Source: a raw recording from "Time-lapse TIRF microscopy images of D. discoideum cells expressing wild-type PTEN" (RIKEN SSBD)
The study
PTEN is a PI(3,4,5)P3 phosphatase that shuttles between cytoplasm and plasma membrane. The collection has one field each of wild-type PTEN and seven mutants (PTEN1 to PTEN7) with progressively less positive charge in the c-alpha-2 helix of the C2 domain, plus a short close-up.

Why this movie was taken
It is the PTEN5 field of that series, one recording not chosen for its content. Cells were starved 4 h, with cAMP pulses in the last 3 h, and overlaid with agarose; no stimulus, gradient or drug during imaging is recorded. TIRF shows the glass-facing membrane. Grey is TMR on PTEN5-Halo: small spots within a cell are labelled molecules at the membrane, and a spot can vanish by unbinding, blinking or bleaching. Spots outside cells are probably dye or debris. 235 frames, 33 ms apart, 2.17 to 9.97 s; earlier frames with a fading glow are omitted, and a trace may remain. Listed scale 0.033 µm per pixel, unverified, perhaps twofold too small. Smoothed, background-subtracted, not bleach-corrected; contrast is set per movie. The bright top band and dark left margin are probably artefacts.

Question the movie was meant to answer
Where do PTEN5 spots appear on the glass-facing membrane, how long do they last, and do they move?

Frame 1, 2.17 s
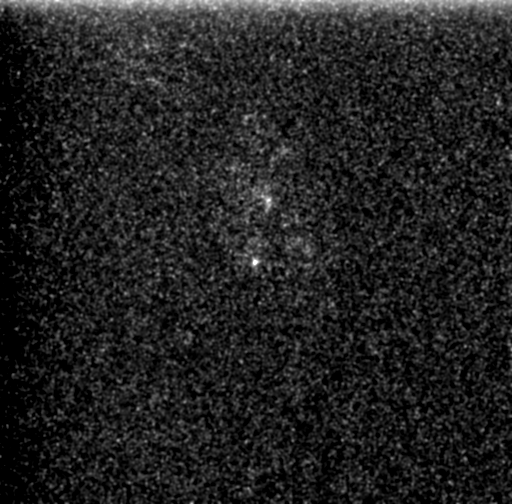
The system is the inner face of a starved, aggregation-competent Dictyostelium cell's plasma membrane, where PTEN removes the 3-phosphate from PI(3,4,5)P3 and regenerates PI(4,5)P2. In other work on migrating cells, PTEN is depleted at the PI(3,4,5)P3-rich front and enriched at the sides and rear, which helps confine the front. It does this by exchange: cytosolic molecules dock briefly on the membrane, through an N-terminal PI(4,5)P2-binding motif and basic surfaces including the C2 domain, then leave. PTEN5 has lost positive charge in the c-alpha-2 helix, so its grip on anionic lipids may be weaker. The movie probes where single PTEN5-Halo molecules dock, how long they stay and whether they diffuse.

At this moment few PTEN5 molecules stand out at the membrane. One compact, bright spot is a good candidate for a bound molecule; a second, less compact one sits in a hazier patch and could be a moving molecule, several close together, or locally raised signal. The faint haze around both probably marks part of a cell's footprint, through out-of-focus cytosolic PTEN5, residual early glow or cell autofluorescence, but no cell edge or front-rear axis is clear. Sparse labelling or earlier bleaching could also explain the low count, and one frame cannot give lifetime or motion.

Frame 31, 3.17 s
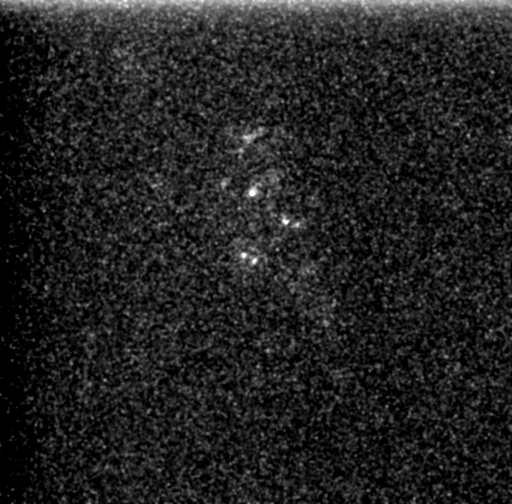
PTEN5 molecules are exchanging rapidly at the glass-facing membrane. Over this second, several spots come up across the hazy patch and are gone within about a third of a second, as expected if cytosolic molecules dock weakly and fall off, although blinking or bleaching would look the same. The current frame shows about five clear spots instead of two, but the number falls as well as rises along the way, so this is probably chance overlap of brief visits, not recruitment. The spots stay within the patch, which supports its being a cell footprint.

Two sites behave differently. The compact spot from the first note is present in every frame at steady brightness, while neighbours appear beside it. It wanders smoothly by roughly 0.1 µm at the listed scale, whereas a faint isolated spot outside the cell stays fixed, so it is more likely PTEN5 held on the membrane than dye stuck to the glass, though a small aggregate carried by the cell remains possible. A central site comes up at about 2.5 s, fades briefly near 2.77 s and is again present in every frame from 2.84 s, as a held molecule that blinks or repeated docking at one place would look. Diffusion of the brief spots remains unresolved.

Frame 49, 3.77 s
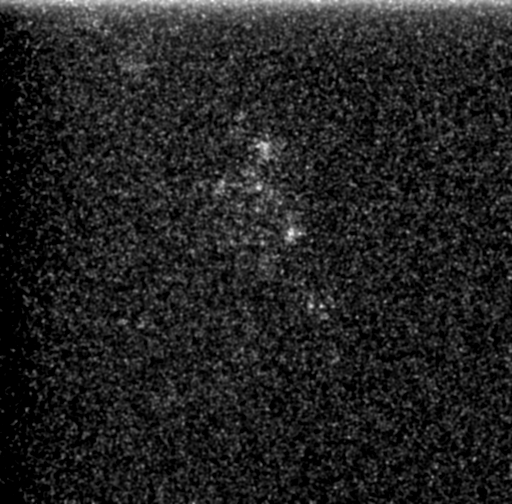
PTEN5 continues brief visits to this membrane, but one bright spot shows a far longer stay. One member of the closely spaced pair, which is the compact spot of the first note, is present in every frame through 3.70 s while others come and go, and is dark at 3.74 and 3.77 s. That is an unbroken stay of at least 1.5 s. It creeps by about 0.1 µm at the listed scale over this interval, keeps a steady brightness and is lost almost in one step, which fits one molecule diffusing very slowly or carried with the membrane, then unbinding or bleaching; a blink could still bring it back.

Its partner seems to shift over about 0.1 s before it is lost, possibly lateral diffusion, but a departure and a nearby new docking would look alike. The central site lasts until about 3.3 s and then fades, with only a weak spot near it now, which favours intermittent binding or blinking over steady retention. Several remaining spots look blurred, perhaps because molecules move during the exposure or lie close together. Weak spots beyond the main patch suggest that the footprint extends further, without revealing cell polarity.

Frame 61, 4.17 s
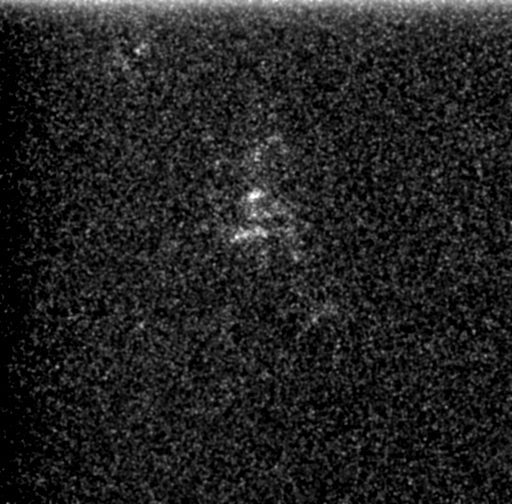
PTEN5 keeps turning over at this membrane, with one short run of possible lateral movement. A bright spot at one end of the main patch at 3.90 s has near neighbours until 4.00 s, displaced first outward and then back. At 4.04 s the signal reappears about 0.8 µm farther out at the listed scale, too large a step for one frame, so this is more likely a second visit. That second spot then moves steadily outward by about 0.3 µm until 4.14 s and is gone by 4.17 s. One molecule diffusing on the lipid before unbinding or bleaching would look like this, but successive dockings remain possible in a crowded patch.

The bright bar now near the patch's other end may be a molecule moving during the exposure or several lying side by side. The spots of 3.77 s have mostly been replaced, with no steady build-up.

Beyond the patch, a spot holds nearly still from 3.80 to 3.90 s, as a brief docking on a thinner part of the same footprint would. An isolated weak spot elsewhere keeps returning at exactly the same position, so it is probably stuck dye. Another outlying area has recurrent haze and now a brighter spot, perhaps a second contact or another cell.

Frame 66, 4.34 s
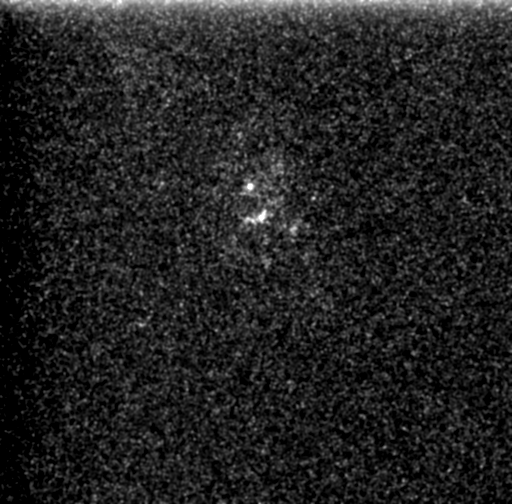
PTEN5 goes through a lull and a rebound at this membrane, which fits a small number of molecules docking independently for very short times. The bright bar is gone one frame later. The spot beside it lasts until 4.20 s as a stretched streak, perhaps one molecule moving during the exposure or two neighbours. At 4.24 and 4.27 s only dim, mottled signal fills the footprint. That signal could be fast-moving, smeared molecules or out-of-focus cytosolic PTEN5.

Bright signal returns at 4.30 s. One cluster stays in nearly the same place through 4.34 s and changes shape, as slow movement or overlapping neighbours would. A new round spot at 4.34 s looks nearly stationary during its exposure. It lies close to the site lost after 4.20 s, but the gap allows either re-docking or blinking, so this is not a tracked stay.

The outlying fixed spot brightens, vanishes and returns faintly in place, which strengthens the stuck-dye reading. The spot in the other hazy area lasted only one frame, while faint haze remains there.

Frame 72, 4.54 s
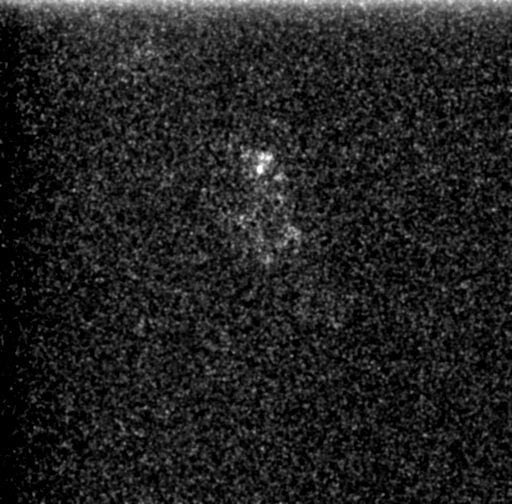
PTEN5 molecules arrive in a short run near one end of this footprint, while the rest of the membrane turns over. The round spot of 4.34 s is gone one frame later, consistent with a brief visit. The cluster beside it lasts longer: from 4.34 to 4.40 s its brightest part lies about 0.4 and then 0.2 µm farther along at the listed scale, while fading, and only weak signal remains by 4.44 s. Steps this large in 33 ms would need fast diffusion of a weakly held molecule, so neighbours taking turns explain the irregular shape at least as well.

Toward the patch's end, bright spots are already present at 4.37 s, and signal becomes a close pair at 4.47 s. One member weakens at 4.50 s, and both sites are bright again at 4.54 s. Repeated docking, blinking or small movements would explain this; a lasting PTEN5-rich domain, or polarity, cannot be inferred from 0.1 s.

Two outlying areas show faint haze and short-lived spots, which makes other membrane contacts or cells plausible. The fixed spot again flickers in place.

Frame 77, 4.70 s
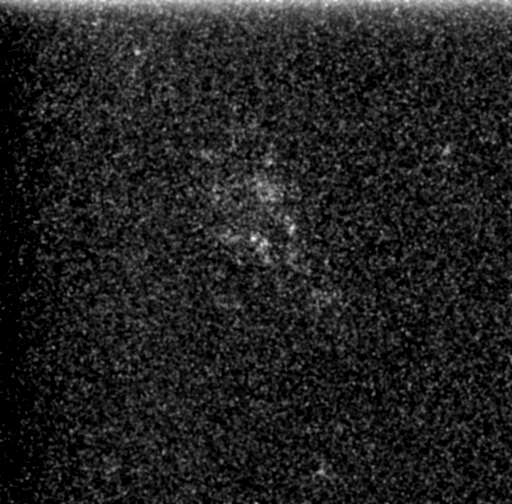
PTEN5 does not hold its concentration at one end of the footprint. One of the close pair stays nearly in place at 4.57 s and leaves only weak signal by 4.60 s, and a new bright spot slightly farther into the patch at 4.64 s lasts a single frame, leaving haze. These are the short visits expected of a weakly held molecule, not polarization.

By 4.70 s the clearer spots lie at the patch's opposite end. One site there carries signal in nearly the same place in every frame from 4.57 to 4.70 s, brightest at 4.67 s. Signal near this place has recurred since the recording began, so repeated docking on favourable or close-lying membrane is at least as likely as one slow or held molecule. Nearby spots rearrange too closely to track.

Faint, sometimes streaked signal recurs beyond this end, perhaps a thin extension of the footprint or a neighbouring contact. Another outlying area again shows haze with flickering spots, modestly supporting a second contact; isolated new spots elsewhere are uninterpretable.

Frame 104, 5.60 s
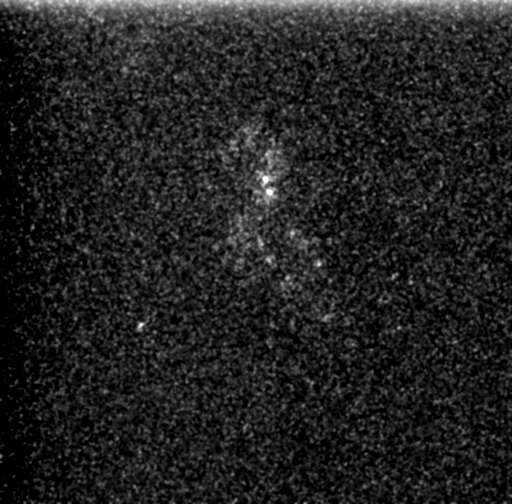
PTEN5 occupies one small part of the central footprint much of this time. After dim mottling at 4.84 s, one site there carries resolved signal in nearly every frame from 4.94 to 5.40 s, steady and bright from 5.00 to 5.17 s, weaker later, faint or missing at 5.44 and 5.47 s and bright again from about 5.50 s. Around it the arrangement keeps changing, from a pair at 5.00 s to a row of three at 5.17 s and two at 5.60 s. The steady part is probably a stay of about 0.3 s by one molecule; the later return could be re-docking, a molecule that blinks, or membrane pressed closer to the glass. A local preference is likely, but polarity remains unshown.

At the other end, haze and occasional spots form a band leading away from the patch, which makes a thin extension of this cell more likely. The separate hazy area also persists, consistent with a second contact. The bright isolated spot at 5.60 s has faint earlier signal at its position, so it is probably stuck dye.

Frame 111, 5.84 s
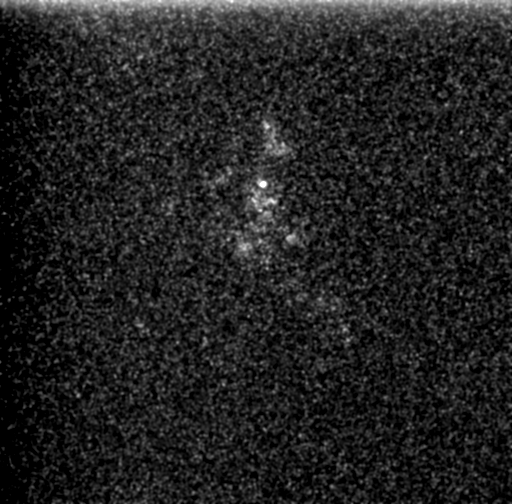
One PTEN5 molecule probably stays bound here for at least 0.23 s while neighbouring molecules turn over. In the active part of the footprint, one member of the pair from 5.60 s appears in every frame through 5.84 s and creeps along the patch toward its middle by about 0.2 µm in all at the unverified listed scale. The small, mostly one-way steps suit slow diffusion or transport with the membrane or cell. Repeated docking at one site explains an unbroken run less easily, though close neighbours keep it possible.

Its partner is gone by 5.67 s, and a replacement is bright at 5.80 s but leaves only mottled signal by 5.84 s. A cluster farther out peaks at 5.77 s and fades within two frames, so crowding is again transient. In the extension at the opposite end, a spot recurs near one place until 5.70 s, perhaps another brief stay. The isolated spot flickers in place, strengthening the stuck-dye reading.

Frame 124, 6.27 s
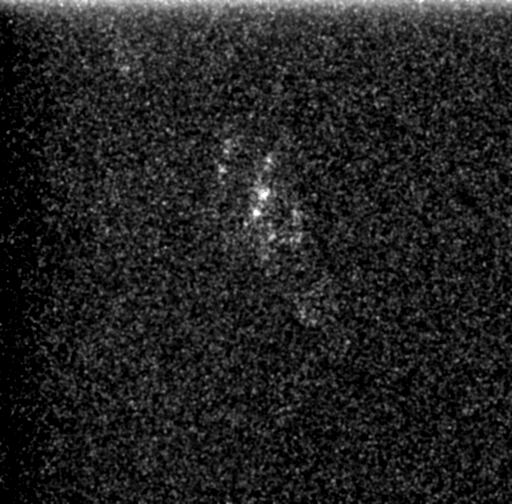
The probable long-bound PTEN5 molecule stays on the membrane well beyond 0.23 s and keeps creeping. It is present in every frame from 5.84 to 6.20 s, which extends the stay that began by 5.60 s to about 0.6 s. It drifts about another 0.1 µm along the patch by 6.17 s at the listed scale. The lengthwise drift is not clearly slower than before, so slow diffusion or movement with the membrane explains the whole run better than a molecule that stops. An unbroken series of re-dockings at one place is less likely but not excluded. A second spot joins it at 6.20 s, and at 6.27 s the brightest signal lies between the two sites, so its fate is unclear.

Around it, turnover continues. A close pair farther out at 6.04 s becomes one bright spot at 6.14 s and weak signal afterward. Another site toward the patch's middle appears at 6.14 s and is followed by nearby spots through 6.27 s, possibly one molecule moving. A bright spot where the extension begins at 6.14 s leaves only weak signal at 6.20 s, showing that probable brief docking is not confined to the active end.

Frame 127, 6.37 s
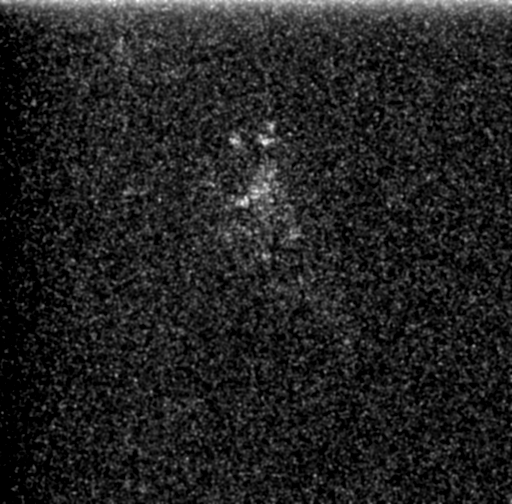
The probable long-bound PTEN5 molecule has likely left, gone dark or slipped out of traceability, and the footprint is back to faster turnover. At 6.27 s its best candidate is a blur in the central pair, already a larger step from the last clear position than any before. It persists at 6.30 s, then leaves only mottled signal at 6.34 s, so the stay ends at no more than about 0.8 s if it was one molecule.

The pair's other member holds nearly the same place through 6.30 s, has a counterpart about 0.2 µm away at 6.34 s by the listed scale, and is gone by 6.37 s, a visit of about 0.1 s with little movement. A spot now to its side is about 0.7 µm away after 33 ms, so a new docking is likelier than diffusion.

Farther out at the active end, weak signal at 6.30 to 6.34 s becomes three clear spots at 6.37 s. Independent dockings, or molecules slowing enough to resolve, would explain this; one frame does not show recruitment. Signal in the extension fades, without indicating that the cell has withdrawn it.

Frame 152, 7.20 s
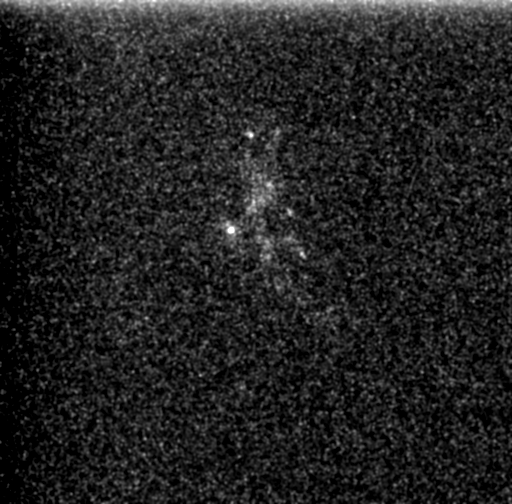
PTEN5 keeps turning over across most of the footprint, but one molecule or site beside the central haze is held toward the end. Of the three spots at the outer end at 6.37 s, probably only one has a near counterpart at 6.50 s, and the bright signals in the central haze lie in different places at 6.50, 6.64 and 6.94 s. Between them, 6.77 s is another lull with only dim mottling. Independent brief dockings explain this. From 7.00 s, by contrast, a spot at the edge of the haze keeps nearly the same place in every frame through 7.20 s, as a slowly moving bound molecule or rapid re-docking would.

By 7.20 s the brightest molecule is a compact spot at the side of the footprint, already there at the same place and brightness one frame earlier. Its roundness suggests little motion during the exposure. Weak signal near this place at 6.77, 7.00 and 7.14 s hints at earlier visits or membrane close to the glass there.

Streaks and spots return along the extension from 6.64 s, so the cell has not withdrawn it and PTEN5 probably still docks there. The separate contact's faint haze also persists.

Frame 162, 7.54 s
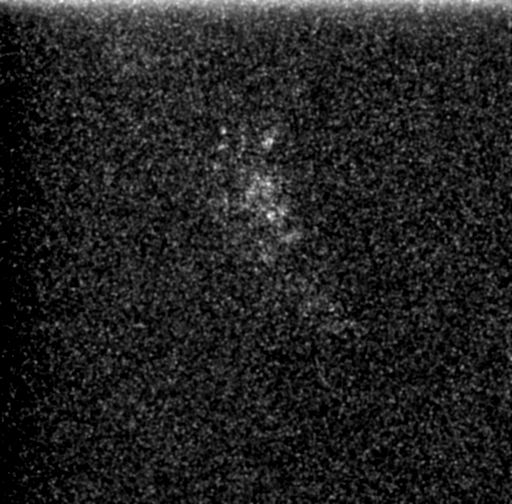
Two PTEN5 molecules probably stay bound almost without moving while others around them come and go. The compact molecule at the side of the footprint keeps its place, round shape and brightness in every frame from 7.20 to 7.34 s, then is gone at 7.37 s. With the frame before 7.20 s, that is a stay of about 0.2 s, and the loss while still bright suits one molecule unbinding, bleaching or going dark.

A second site, at the edge of the central haze, carries signal in every frame from 7.20 to 7.50 s, weaker at 7.20 and 7.30 s, and is only weak at 7.54 s. It was already occupied at 7.00 s, so the run is about 0.5 s. A held molecule that blinks would explain its nearly fixed position, as would re-docking at one place or dye stuck beneath the cell.

By 7.54 s neither stands out. Dimmer spots now fill the central haze and the end opposite the extension, suggesting briefer or more mobile molecules. The extension still shows intermittent weak signal, without any clear lasting stay.

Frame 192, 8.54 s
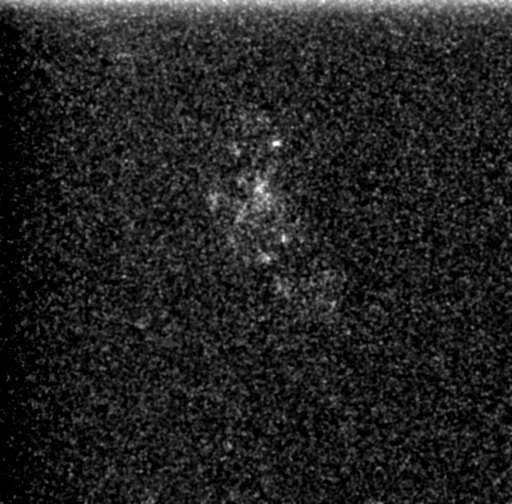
PTEN5 keeps returning to two nearly fixed places at the end of the footprint where the extension begins, while most of the membrane turns over. The more persistent site is dim and carries signal in nearly every frame from 7.54 to 8.54 s. Its neighbour flickers more strongly but is also lit in most frames, brightest at 7.70, 8.20 and 8.37 s. Re-docking at favourable lipid or where membrane lies close to the glass would explain this, as would a held structure. Both places have shifted by about 0.2 to 0.3 µm at the listed scale since the fifth second of the recording, while the spot outside the cell has not moved, so dye stuck to the glass is less likely.

Elsewhere, one member of a bright central pair at 7.70 s lies close to the site held since 7.00 s; it lasts until 7.77 s and leaves only haze afterward. Spots at the opposite end keep changing position, although the compact one at 8.54 s has been there for three frames, about 0.1 s, shifting slightly. Spots have not become obviously rarer, so unbleached cytosolic PTEN5 is probably still resupplying the membrane.

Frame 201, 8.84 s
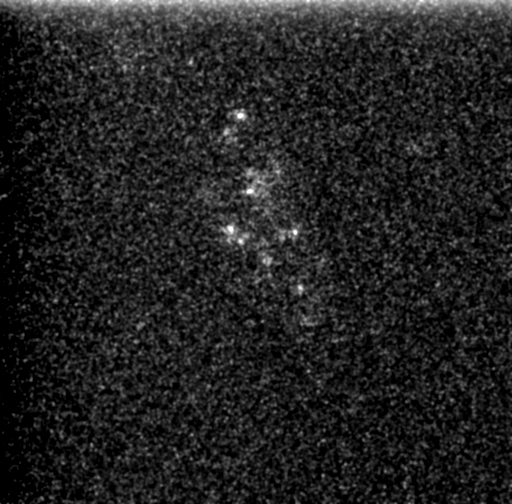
PTEN5 thins to a lull and then rebounds across the footprint, again without settling in one region. The compact molecule of 8.54 s is gone a frame later, and by 8.74 to 8.77 s mostly weak spots remain. At 8.84 s about six clear spots are scattered from the far end to the extension. A scatter this wide suits independent dockings coinciding better than local recruitment.

The dim, persistent site near the extension's base still carries signal in every frame, at almost exactly the same place, so a held source is plausible alongside re-docking on favourable membrane.

Within the extension, a bright PTEN5 spot stays nearly still in four consecutive frames from 8.60 to 8.70 s and is gone by 8.74 s, a visit of about 0.13 s if it is one molecule. Signal returns close by at 8.84 s, by re-docking or recovery from a blink. This is clear support for PTEN5 docking there. A spot beside the central haze steps sideways between 8.57 and 8.64 s, but diffusion and replacement look alike.

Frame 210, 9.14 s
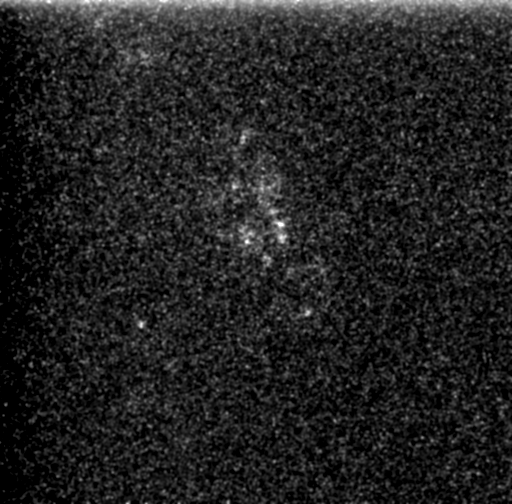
One PTEN5 molecule probably stays bound for about 0.2 s at the footprint's end opposite the extension, hardly moving. Its compact, bright spot is at nearly the same place in every frame from 8.84 to 9.04 s and gone by 9.07 s; loss while still bright suits one molecule unbinding, bleaching or going dark. A weak spot at 9.10 s lies too far away to be a likely continuation.

Where the pair beside the central haze was, one bright member holds position for about 0.13 s, until 9.00 s. Its neighbour, brightest at 8.97 s, fades at 9.00 s but then carries weak, nearly stationary signal through 9.14 s, as a molecule that dims or blinks, or repeated docking, would. By 9.14 s the clearest spots are on the opposite side of the patch, where signal had recurred, so turnover continues.

Within the extension, a spot recurs at one place from 9.04 to 9.14 s, again consistent with a brief, nearly stationary visit. The dim site near the extension's base has not moved during this interval, so a held source remains as plausible as repeated docking.

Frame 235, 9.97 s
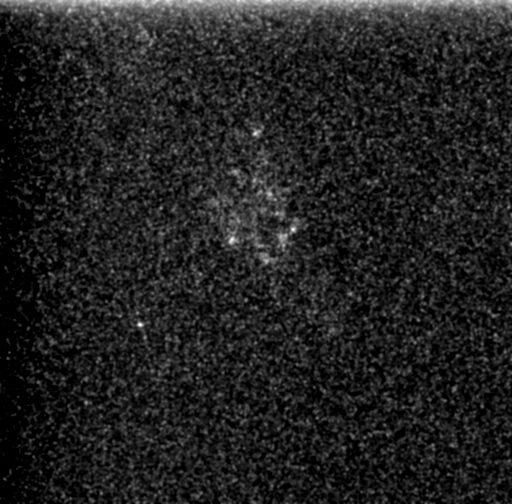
PTEN5 is still turning over on this footprint when the recording ends, with one longer stay. The bright spots of 9.14 s are mostly replaced by 9.27 s, and a compact molecule near the middle at 9.84 s has no close counterpart before or after. At the side of the footprint, however, a spot holds nearly the same place in every frame from 9.67 to 9.97 s, about 0.3 s and still present at the end; a slow bound molecule fits best.

In the extension, PTEN5 is bright from 9.54 to 9.60 s, creeping slightly, and again nearby at 9.70 s, then absent by 9.84 s. One slowly moving molecule or two dockings would fit. Only haze remains there at 9.97 s.

The dim site near the extension's base carries signal in almost every frame, and short averages trace it back to about 4.2 s without fading. It is broader than most clear spots, so repeated docking on close-lying membrane, or a blurred structure in the cell, explains it better than one bound molecule. Another nearby site also recurs throughout this interval.

Overall, PTEN5 appears across the footprint, mostly as visits of about 0.03 to 0.2 s; about 1% of linked spots reach 0.3 s, and one lasts 1.5 s. Bleaching and blinking make these apparent times, and no polarity emerges.

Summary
PTEN limits PI(3,4,5)P3 signalling by docking on the plasma membrane, dephosphorylating the lipid and returning to the cytoplasm. The PTEN5 mutant still appears to make these visits to the glass-facing membrane, despite its weakened C2-domain charge. Time-averaged signal outlines an oval cell footprint, about 5 µm long at the listed scale, with a tapering extension. Spots come and go across it throughout, many replaced from one frame to the next. Dim moments (4.27, 4.84, 8.77 s) are chance: the number of clear spots, about four per frame, varies no more than independent docking would.

A few stay longer. The compact spot of the first frame is unbroken from 2.17 to 3.70 s, then lost almost in one step. Another creeps from 5.50 to at least 6.20 s, a site beside the central haze is occupied from 7.00 to 7.77 s, and others hold for 0.2 to 0.3 s (7.17–7.34, 8.84–9.04, 9.67–9.97 s). Spot numbers hold steady to the end, so unbleached cytosolic PTEN5 probably keeps resupplying the membrane. No front-rear polarity can be assigned, and catalysis and PI(3,4,5)P3 are not visible.

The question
Partly answered. PTEN5 spots appear over the whole footprint, most densely in the central haze and near the base of the extension. The extension receives about 40% as many per area as the main body, still far above the background outside the cell. Front and rear cannot be told apart.

When bright spots are linked between frames, about 72% last one frame, 92% at most three, and 1% reach 0.3 s; the longest single stay is at least 1.5 s. These are apparent times, because blinking, bleaching and missed detections also end spots. In the wild-type field of this series, spots are denser and about 18% of linked spots reach 0.3 s, while the PTEN6 field resembles this one. One field each is weak evidence, but it fits weaker holding.

Movement is the weakest part. The long-lived spots creep by about 0.1 to 0.3 µm in all; the 2.17–3.70 s spot spreads at roughly 0.004 µm²/s, or 0.015 if the scale is twofold too small, near the slowest state reported for wild-type PTEN (PMC6203803). The jumps at 4.34–4.40 s could be neighbours taking turns, and fast molecules may blur into the haze.

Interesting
1. PTEN5 signal recurs at two places near the extension's base. One, dim and broader than most clear spots, lasts from about 4.2 s to the end; the other appears in every half-second average and drifts about 0.7 µm over the recording. A spot outside the cell stays fixed, so these places probably belong to the cell, not the glass. Favourable lipid, close adhesion or a blurred structure would fit. Recurrence is fairly certain, its cause is not. Imaging a PI(4,5)P2 sensor and a membrane marker together, with dye-only cells as a control, would test this.

2. PTEN5 may bind in more than one state: most visits are brief, but a few last 0.5 to 1.5 s with very slow movement. Wild-type PTEN shows several binding states in other work (PMC6203803). Confidence is moderate, since there are few long stays. Automated tracking of many cells at several laser powers could separate binding states from bleaching.

3. PTEN5 probably docks in the extension (3.80–3.90, 8.60–8.70, 9.54–9.60 s). If this is a retracting tail or a pseudopod, the docking means different things. Confidence is fairly high for docking, low for identity. A PI(3,4,5)P3 sensor, a membrane marker and longer imaging of migration would identify it.

